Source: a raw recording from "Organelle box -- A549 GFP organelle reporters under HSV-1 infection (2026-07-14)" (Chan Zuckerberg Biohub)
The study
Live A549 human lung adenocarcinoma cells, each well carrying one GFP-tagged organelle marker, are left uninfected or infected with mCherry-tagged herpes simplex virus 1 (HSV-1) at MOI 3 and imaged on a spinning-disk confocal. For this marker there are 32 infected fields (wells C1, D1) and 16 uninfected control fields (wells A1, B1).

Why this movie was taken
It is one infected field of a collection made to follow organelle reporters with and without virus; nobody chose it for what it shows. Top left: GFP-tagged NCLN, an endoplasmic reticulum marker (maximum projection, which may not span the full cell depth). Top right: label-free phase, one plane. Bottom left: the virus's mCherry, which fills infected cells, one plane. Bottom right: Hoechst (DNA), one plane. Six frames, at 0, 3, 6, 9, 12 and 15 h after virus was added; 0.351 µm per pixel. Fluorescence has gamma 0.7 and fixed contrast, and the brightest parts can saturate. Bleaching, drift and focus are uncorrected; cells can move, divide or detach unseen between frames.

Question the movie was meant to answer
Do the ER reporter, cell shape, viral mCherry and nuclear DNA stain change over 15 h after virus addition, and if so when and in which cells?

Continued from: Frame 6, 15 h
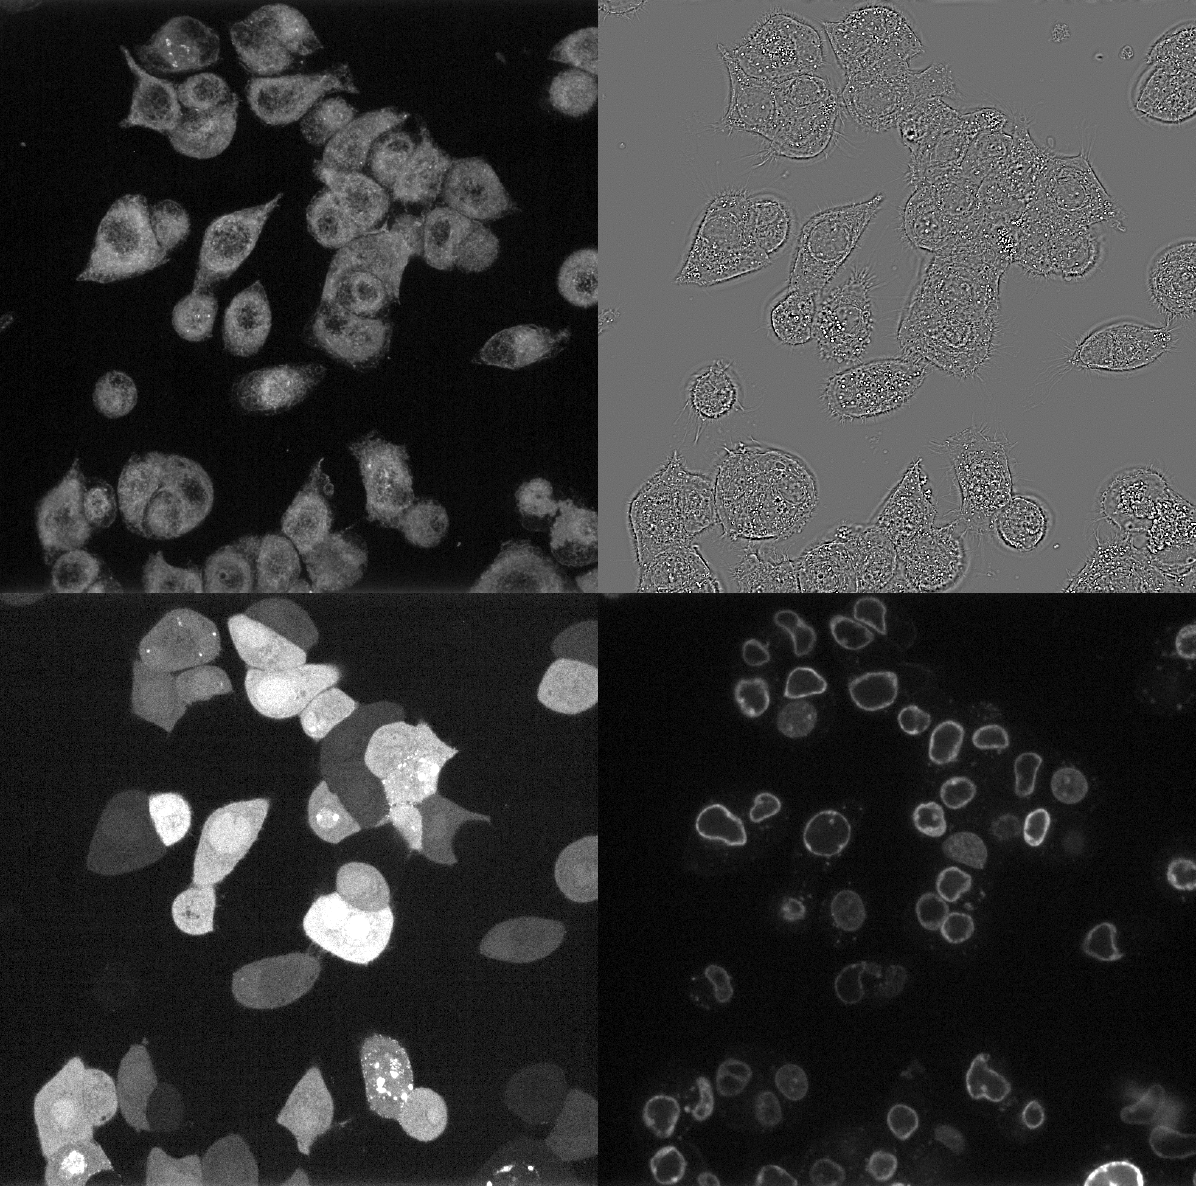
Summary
HSV-1 takes over this A549 field cell by cell. At 0 h, spread cells share close contacts, NCLN marks cytoplasmic ER and nuclei hold textured chromatin. By 3 h several cells round and the islands loosen, while only four cells show faint viral mCherry. By 6 h roughly a dozen more are positive at very different levels, and Hoechst moves to the rims of hollow, often indented nuclei. In other work, expanding replication compartments push chromatin outward this way (PMC6832731); they are not labelled here. At 9 to 12 h expression climbs and reaches most of the central island, which contracts, although some early-rounded cells re-spread. By 15 h the earliest cells plateau, several well below display saturation, while late cells are still turning on. Staggered onset probably reflects host nuclear state and viral dose; entry time alone did not explain it elsewhere (PMC5671993), and secondary spread could add late cells. The ER keeps its cytoplasmic and perinuclear layout, but NCLN signal falls by about half. No mitotic figure appears at any time point, and the number of nuclei hardly changes.

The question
Largely answered. Viral mCherry changes clearly: absent at 0 h, in a few cells at 3 h, many by 6 to 9 h and most by 15 h. Hoechst also changes clearly, from textured to rim-like, mainly in positive cells (3 to 15 h) and sometimes before obvious mCherry. Cell shape changes by 3 h: the ER-filled area falls from about 55% to 36% of the field by 15 h. Two other infected fields contract similarly, one in the second well starting only at 6 h, whereas three uninfected fields spread and contain dividing cells. Contraction and growth arrest therefore go with virus, though detectable mCherry often comes later than contraction in a given cell. NCLN per covered area drops about 41 to 49% in the three infected fields and 16 to 24% in the uninfected ones, so bleaching explains only part. Host shutoff, known for HSV-1 (PMC7925104), could add to it. The fall is similar in mCherry-bright and mCherry-dark cells, however, and wells differ, so the cause is not settled.

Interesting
First, the large cell left of the central island has a hollow nucleus by 6 h yet stays dim through 15 h beside a bright small neighbour. A dim cell in the top pair behaves likewise. Chromatin displacement may be uncoupled from viral protein output, or a large volume may dilute mCherry. The observation is fairly sure, the cause unknown; total mCherry per cell and ICP8 and late-protein staining would test it.

Second, two cells between the islands become one body at 12 h, with one hollow and one textured nucleus in nearly even mCherry, and two island cells share mCherry at 15 h. This could be virus-driven fusion, but fusion is rare in HSV-1 infections without syncytial mutations (PMC5962101). Confidence is low, because overlap fits; use a membrane dye, z-stacks and mixed cytoplasmic labels.

Third, top cells round by 3 h, before detectable mCherry, and some re-spread by 9 h while infected. Their chromatin is not condensed, so mitotic rounding is unlikely; early viral signalling or handling stress could explain it. The rounding is clear, its cause uncertain. Compare mock and UV-inactivated virus at ten-minute intervals.

